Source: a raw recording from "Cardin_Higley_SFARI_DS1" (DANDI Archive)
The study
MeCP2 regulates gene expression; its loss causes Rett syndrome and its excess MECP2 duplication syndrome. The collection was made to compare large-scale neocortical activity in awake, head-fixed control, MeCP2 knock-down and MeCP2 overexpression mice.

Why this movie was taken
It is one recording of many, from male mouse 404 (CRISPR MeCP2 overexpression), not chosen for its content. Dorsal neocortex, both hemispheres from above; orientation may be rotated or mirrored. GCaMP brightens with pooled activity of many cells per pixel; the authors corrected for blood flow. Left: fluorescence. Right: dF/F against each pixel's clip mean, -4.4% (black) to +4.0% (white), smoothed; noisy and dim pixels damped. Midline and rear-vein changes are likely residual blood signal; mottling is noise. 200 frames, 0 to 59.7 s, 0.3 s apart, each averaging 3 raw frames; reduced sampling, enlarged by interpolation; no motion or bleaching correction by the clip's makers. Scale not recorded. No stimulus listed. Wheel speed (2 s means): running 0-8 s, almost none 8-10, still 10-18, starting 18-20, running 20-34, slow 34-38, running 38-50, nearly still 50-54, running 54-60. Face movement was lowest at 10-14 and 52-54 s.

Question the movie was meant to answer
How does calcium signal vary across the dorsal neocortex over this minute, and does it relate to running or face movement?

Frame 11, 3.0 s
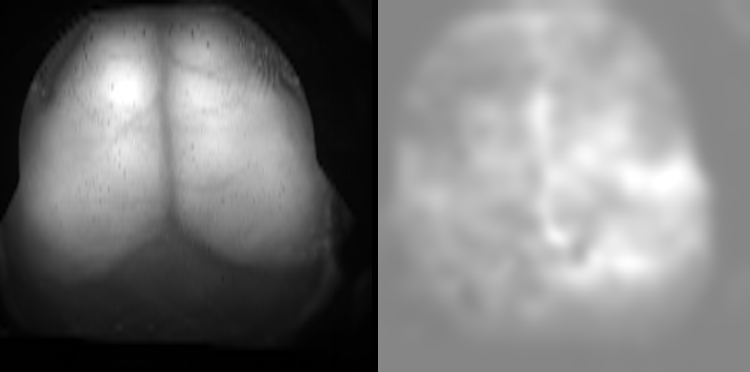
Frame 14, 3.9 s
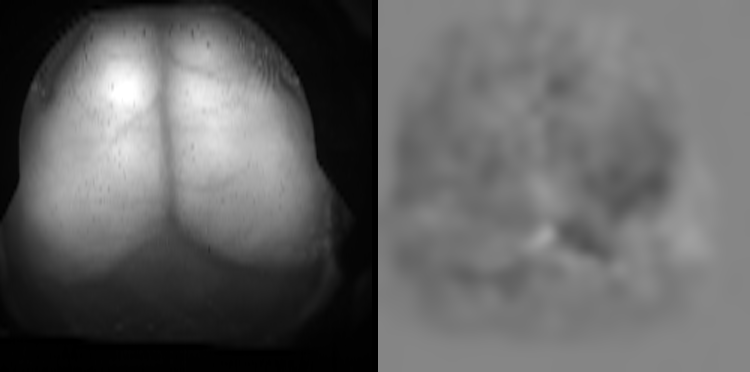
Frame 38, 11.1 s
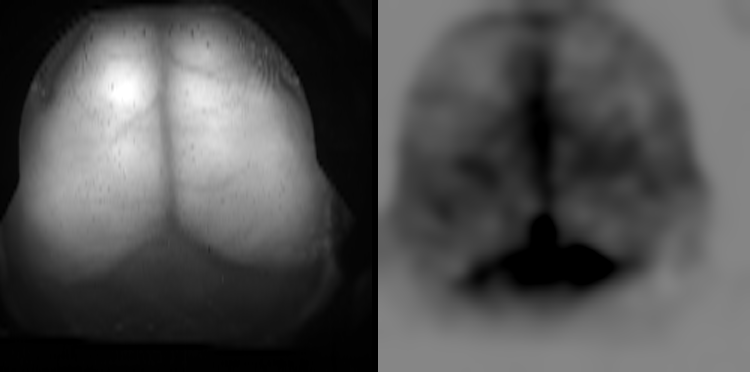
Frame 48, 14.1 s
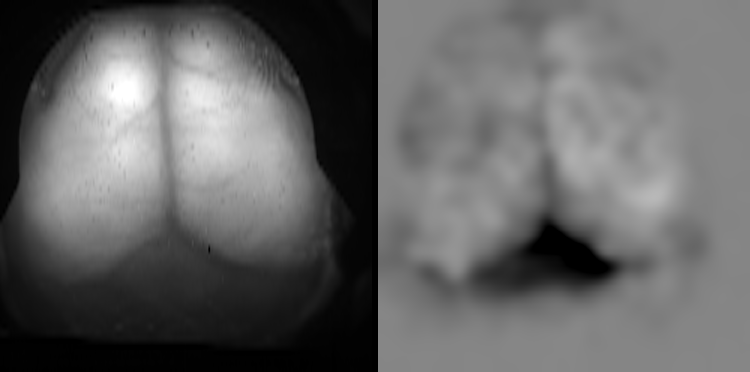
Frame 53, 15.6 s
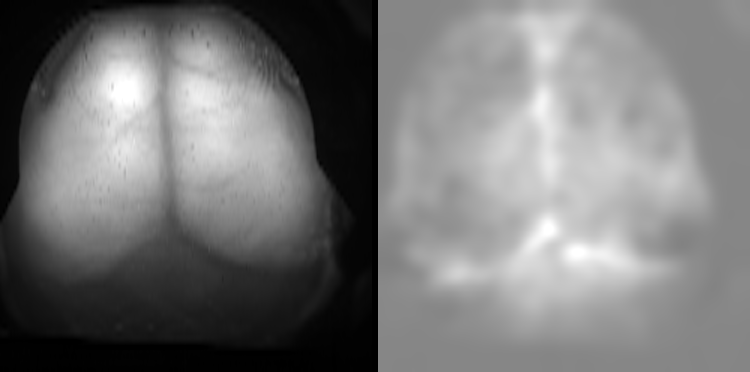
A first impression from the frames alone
One small lateral site is active repeatedly, across running, stillness and a cortex-wide low. By eye, nearly the same lateral site is raised at 2.4-3.0 s (running), 14.4-15.3 s (still, two flares with a dip between) and 50.7 s, when it alone stays slightly above its mean as most cortex falls. It does not clearly travel, and its mirror site barely changes at 14.4 s. The 28.8 s patch sits further back, so it is probably a second focus that earlier notes grouped into one lateral territory. Repeated activity at a fixed site in different behavioural states suggests a local generator or an input independent of running. Sound or whisker contact is the ordinary explanation. A locally hyperexcitable site is a guess; excess MeCP2 is linked to epilepsy in other work, but one mouse cannot show that connection here. Contamination at the brain edge is less likely, because neighbouring edge does not follow it.

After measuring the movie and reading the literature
Matching side-brain spots flare at different times
In one minute of one awake mouse, a small spot near the side edge of the cortex brightened four times and its mirror-image spot brightened twice at other times, so it is not a lone abnormal spot, but what triggered the flares is unknown.

What cannot be shown comes first. Sound, whisker contact, the violet channel, LFP and atlas position are not in these data, so neither cause nor cortical area is established. The one behavioural test possible was negative: 2 of 4 site events fall within a second of a change in running and 2 of 4 of a change in face movement, no more than chance (p 0.22-0.70), with coarse 2 s bins.

The observation itself holds. Four events in one minute arise at nearly the same lateral point: the three the reader listed and one missed at 8.7 s. Each lasts under a second and stands 2-3% above the cortical median. The same four lead in the left fluorescence panel, although that is the same recording. The 28.8 s patch lies further back and is separate. The event at 50.7 s, when only 1.2% of cortex is above its mean, is the least secure: removing tiny image shifts cuts it to 1.3%, while the other three remain clear. Thus 'active in a cortex-wide low' rests on one weakened event.

The idea of a single local generator is not supported. The mirror point has two events, at 5.4-5.7 and 54.6 s. In 4 of 4 site events the mirror barely rises; in 1 of 2 mirror events the site does not rise, and the other is part of bilateral activity. The sides remain weakly correlated (0.09-0.24), so 'mostly one-sided' is right and 'independent' is too strong.

Nor is the site exceptional. Another point has more peaks (6 against 4), and non-Gaussian maxima beyond the surrogate limit occur in 4 of 5 other movies. The exact site repeats in 0 of 5 movies; looser lateral events occur in 2 of 5, the same mouse and another overexpression mouse. No claim about MeCP2 can be made. Published epileptiform GCaMP events exceed 10% and are nearly always bilateral (PMC5604087).

Averaging three raw frames may hide travel between areas, and line sampling, smoothing and interpolation limit position. They would not create opposite timing on two sides, but residual blood signal cannot be fully excluded.

The nearest opened work reports spontaneous sensory motifs (PMC7026117) and weaker left-right coupling away from the midline (PMC6510533). What is left is one more instance. I give ordinary activity of a paired lateral area 75%, without choosing firmly between outside input (45%) and self-generated activity (30%), and a hyperexcitable site 4%.

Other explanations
1. External or movement-linked one-sided input, about 45%: ordinary, but no timing support.
2. Self-generated sensory-like motif, about 30%: known class (PMC7026117); nothing here separates it from an unrecorded stimulus.
3. Residual blood signal, about 10%. For: rear veins change strongly in the 14.4 s event; no violet channel. Against: 0.6-0.9 s duration and focus away from visible veins.
4. Motion or edge effect, about 6%. For: site correlates -0.30 and mirror +0.28 with sideways shift, the opposite signs an edge shift gives; regression weakens the 50.7 s event. Against: shifts <=0.06 px; 3 of 4 site and 2 of 2 mirror events stay at z>3.5 after regression.
5. Hyperexcitable site from excess MeCP2, about 4%. For: 4 events at one point. Against: mirror has events; 2-3% is far below the >10%, mostly broad, nearly always bilateral events of PMC5604087, although local events need not match those; 0 of 1 second recordings repeats the site.
6. Other, about 5%.

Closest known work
NEAREST OPENED: PMC7026117 (passages): spontaneous regional depolarisations in mouse limb and barrel cortex matching sensory responses. Same: focal spontaneous events in sensory cortex. Differs: voltage dye, stress study, area identified by measured sensory templates.
PMC6510533 (passages opened): ongoing activity mostly bilateral; left-right correlation falls with distance from midline. Here it falls from 0.51 to 0.18.
PMC5604087 (passages opened): epileptiform events in GCaMP lines; larger, broader, nearly always bilateral.
PMC6515258 (opened, keyword check only, no match): auditory cortex in MECP2-overexpressing mice.
PMC13326863 (not opened; abstract): whisking bouts and auditory cortex.
LEFT AS NEW: only this instance, a lateral pair with mostly separate events in one MeCP2-overexpressing mouse; no new principle.

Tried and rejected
- Link to running or face changes: I first thought events clustered there; the circular-shift test did not support it, so I dropped it.
- Skewness as proof of a special site: the site beat 500 phase-randomised surrogates, but these are Gaussian. The whole-brain maximum also beat the surrogate limit in 4 of 5 other movies, including the control's vein region, and the left lateral band here beat it too. It shows non-Gaussian events, not abnormality.
- One lone site: rejected by the mirror events.
- Merging 28.8 s with the site: rejected.
- Motion: limits the 50.7 s event, does not remove the others.
- Duplicate frames and ROI saturation: none.
- First registration of 877 lay at a grid edge; redone, r=0.975.
- Group comparison: not possible with one control clip.
PROCESSING: 3-frame averaging to 0.3 s could hide travel or the side that led; every-4th-line sampling, interpolation and 5-px smoothing limit position to about one bin and make spots rounder; subtracting each pixel's clip mean makes 'above mean' relative to this minute; choosing one minute makes event rate unreliable. None would by itself create opposite-side timing. Blood correction was the authors' and cannot be checked here.

